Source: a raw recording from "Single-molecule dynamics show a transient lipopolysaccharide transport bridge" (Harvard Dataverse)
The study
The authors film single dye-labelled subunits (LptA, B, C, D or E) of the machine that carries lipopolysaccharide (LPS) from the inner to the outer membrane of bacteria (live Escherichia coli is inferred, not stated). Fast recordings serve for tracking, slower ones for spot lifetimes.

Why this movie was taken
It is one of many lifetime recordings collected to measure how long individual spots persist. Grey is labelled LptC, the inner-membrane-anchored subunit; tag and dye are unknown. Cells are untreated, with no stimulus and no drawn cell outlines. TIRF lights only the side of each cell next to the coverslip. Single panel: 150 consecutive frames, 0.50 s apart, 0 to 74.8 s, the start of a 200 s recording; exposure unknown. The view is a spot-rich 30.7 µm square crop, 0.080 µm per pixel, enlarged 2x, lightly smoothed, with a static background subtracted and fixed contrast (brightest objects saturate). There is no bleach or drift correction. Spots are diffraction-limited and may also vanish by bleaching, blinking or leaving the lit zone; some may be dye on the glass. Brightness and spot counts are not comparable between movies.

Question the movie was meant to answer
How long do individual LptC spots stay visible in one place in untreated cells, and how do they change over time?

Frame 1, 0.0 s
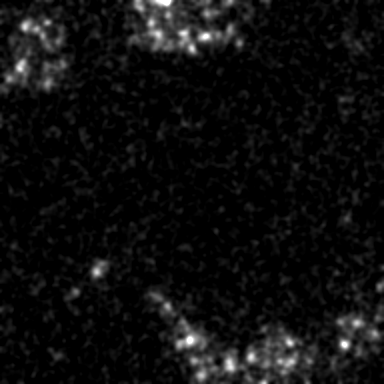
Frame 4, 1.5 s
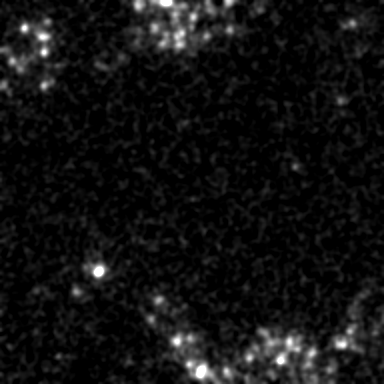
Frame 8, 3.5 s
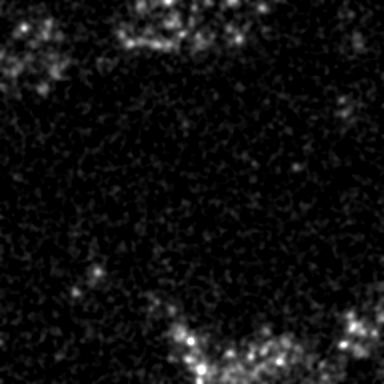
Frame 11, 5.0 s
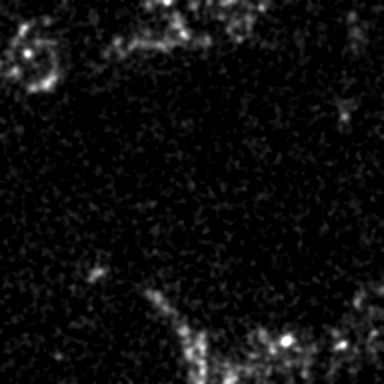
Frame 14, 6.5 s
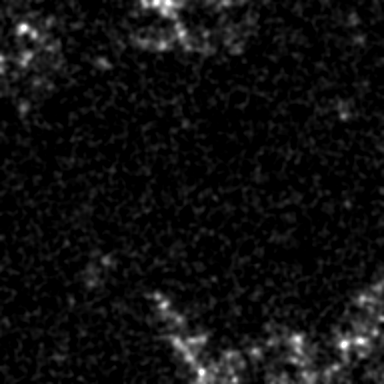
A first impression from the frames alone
Held LptC spots may come in a jittery, flaring kind and a rigid, steady kind. The spots held from 10.5-47 s and 20.6-52 s repeat to within about 0.1 µm in the sampled close-ups, mostly at moderate brightness. The 0-19 s and 30.6-41 s spots move over roughly 0.25-0.3 µm and flare to saturation. The brighter spots should localise better, so their extra spread is unlikely to be noise. Possible meanings are LptC in a full bridge versus LptC loosely corralled or in a multi-molecule site, or cell-borne LptC versus dye on the glass beneath. The last reading matters because the rigid spots, two of the cleanest holds, are also the most glass-like.

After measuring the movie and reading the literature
No clear split into steady and jittery LptC
Four long-lasting spots of a bacterial transport protein were thought to be of two kinds, wobbling and rigid, but three of the four wobble no more than perfectly still test spots would, and only the brightest, overlapped by neighbours, wobbles slightly more.

Against a clean dismissal first: 6 of 21 on-cell holds in this movie spread more than still spots would, about one expected by chance. The decisive biological test, an LptC mutant that cannot join the bridge, was not available.

LptC passes lipopolysaccharide from the inner-membrane pump to the bridge protein LptA, so a spot that stays put may be a molecule locked in a bridge. The first reader proposed that held spots come in two kinds: rigid and steady, or jittery and flaring. The four spots are real and where described; A and D are brighter and often saturate.

Their motion does not divide as claimed. Measured in every frame, A spreads 0.050 µm per axis against 0.051 and 0.049 µm for the 'rigid' C and F; only D is larger, at 0.063 µm. Full ranges are 0.25, 0.33, 0.28 and 0.26 µm. Relative flicker does not separate them, and D flickers least. Three or four sampled frames of one spot give ranges from 0.05 to 0.26 µm, enough to create the impression.

The reader argued that bright spots should localise better, so extra spread must be motion. I therefore added perfectly still spots to the same cells and ran the same tracker. Three of the four named spots (A, C, F) are compatible with standing still; D is not at the 5% level. A does rank above C and F, and its untrimmed spread is 0.059 µm, so the reader's ordering has a faint basis.

Over all on-cell holds 15 of 21 look still. For the remaining six, overlap, successive molecules and real wander are not separated; neighbours visibly merge with D. The excess also grows with brightness (correlation 0.20-0.46), as the reader expected. After dividing by each track's still-spot expectation, one group is preferred at all three noise gains, but with 28 tracks that test would usually miss classes less than about twofold apart. One of five other movies marginally prefers two groups in spread, with brighter spots steadier, opposite to the claim.

So the seen part is a continuum of spreads with a minority above error. Bridge, corral and glass are untested: off-cell spots jitter as much as A, C and F, so jitter cannot identify stuck dye. Saturation, smoothing, membrane projection and frame sampling could each have produced the apparent contrast.

The source paper could not be opened; the record does not mention the matter. The nearest paper opened, on KRas nanodomains (PMC7060040), faces the same confinement-versus-error problem. No new class remains to report.

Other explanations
1. Two real mobility classes (full bridge versus loosely corralled LptC). For: 6/21 holds exceed the still-spot limit; excess grows with brightness. Against: A is compatible with still; no preferred two-group split in the normalised spread. About 10%; no bridge assay or mutant exists here.
2. A minority of holds with real extra motion or several molecules, without distinct classes. For: the same 6/21; D's slow wander (lag-1 correlation 0.46). Against: neighbours merge with D in frames 62 and 75-77; several of the six are long tracks in dense regions (78-150, 38-121, 47-150) that may join successive molecules. About 20% as a real biological effect.
3. Rigid spots are dye on the glass. Off-cell spots are dimmer (72-93 versus 138-145), but their SD (0.046-0.057 µm) matches A, C and F; jitter cannot decide, and the reading is not excluded for any spot.
4. Cell rocking or drift. C-F correlations -0.11, 0.10 (52 frames); A-C 0.33, 0.46 (20 frames). About 3%.

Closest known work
Nearest opened: PMC7060040 (passages): KRas immobile state in ~70 nm domains within ~200 nm domains, slowest state compared with ~40 nm localisation error; same problem of separating confinement from error, different protein and cell. Nothing new is left over here as a class. PMC11898776 (opened, passages): cites the source for Lpt bridge detection in E. coli; itself tracks bulk LPS. PMC8727689 (opened, passages): Lpt bridge disassembles without LPS; biochemical. PMC10842706 (could not be opened): the source. PMC11399105 (search abstract only): BNP-Track, about 50 nm accuracy. PMC13742822 (abstract only): LptC-LptH structures.

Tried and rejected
Tests the claim needs but that cannot be run: an LptC mutant unable to bind LptA (none among the offered movies), and true photon counts (only the processed 8-bit movie). Photon-corrected spread per track was run by injection. A check injection printed background as amplitude and under-modelled off-cell noise; superseded by 28, 35, 36. Noise gain is inferred from off-cell spots; at gain 50, 17 of 28 tracks exceed their limit, at 100 10, at 150 9. Adding flaring to the mixture model, two groups win in 09032020 (113.2 vs 101.3) and LptA (209.0 vs 201.4), not in main (165.7 vs 174.2) or the other three. The synthetic check in a check (50/50 and 50/50) used well-separated classes and overstated the power; a check replaces it. Dark-gap movies were not opened. A check timed out after four movies; a check finished the rest.
Could processing have made it? Yes in part: TIRF projects the curved membrane and overlapping molecules onto one plane, 0.5 s frames may average motion, 2x enlargement and smoothing blend neighbours, fixed contrast saturates A and D, and sampled frames exaggerate range differences.

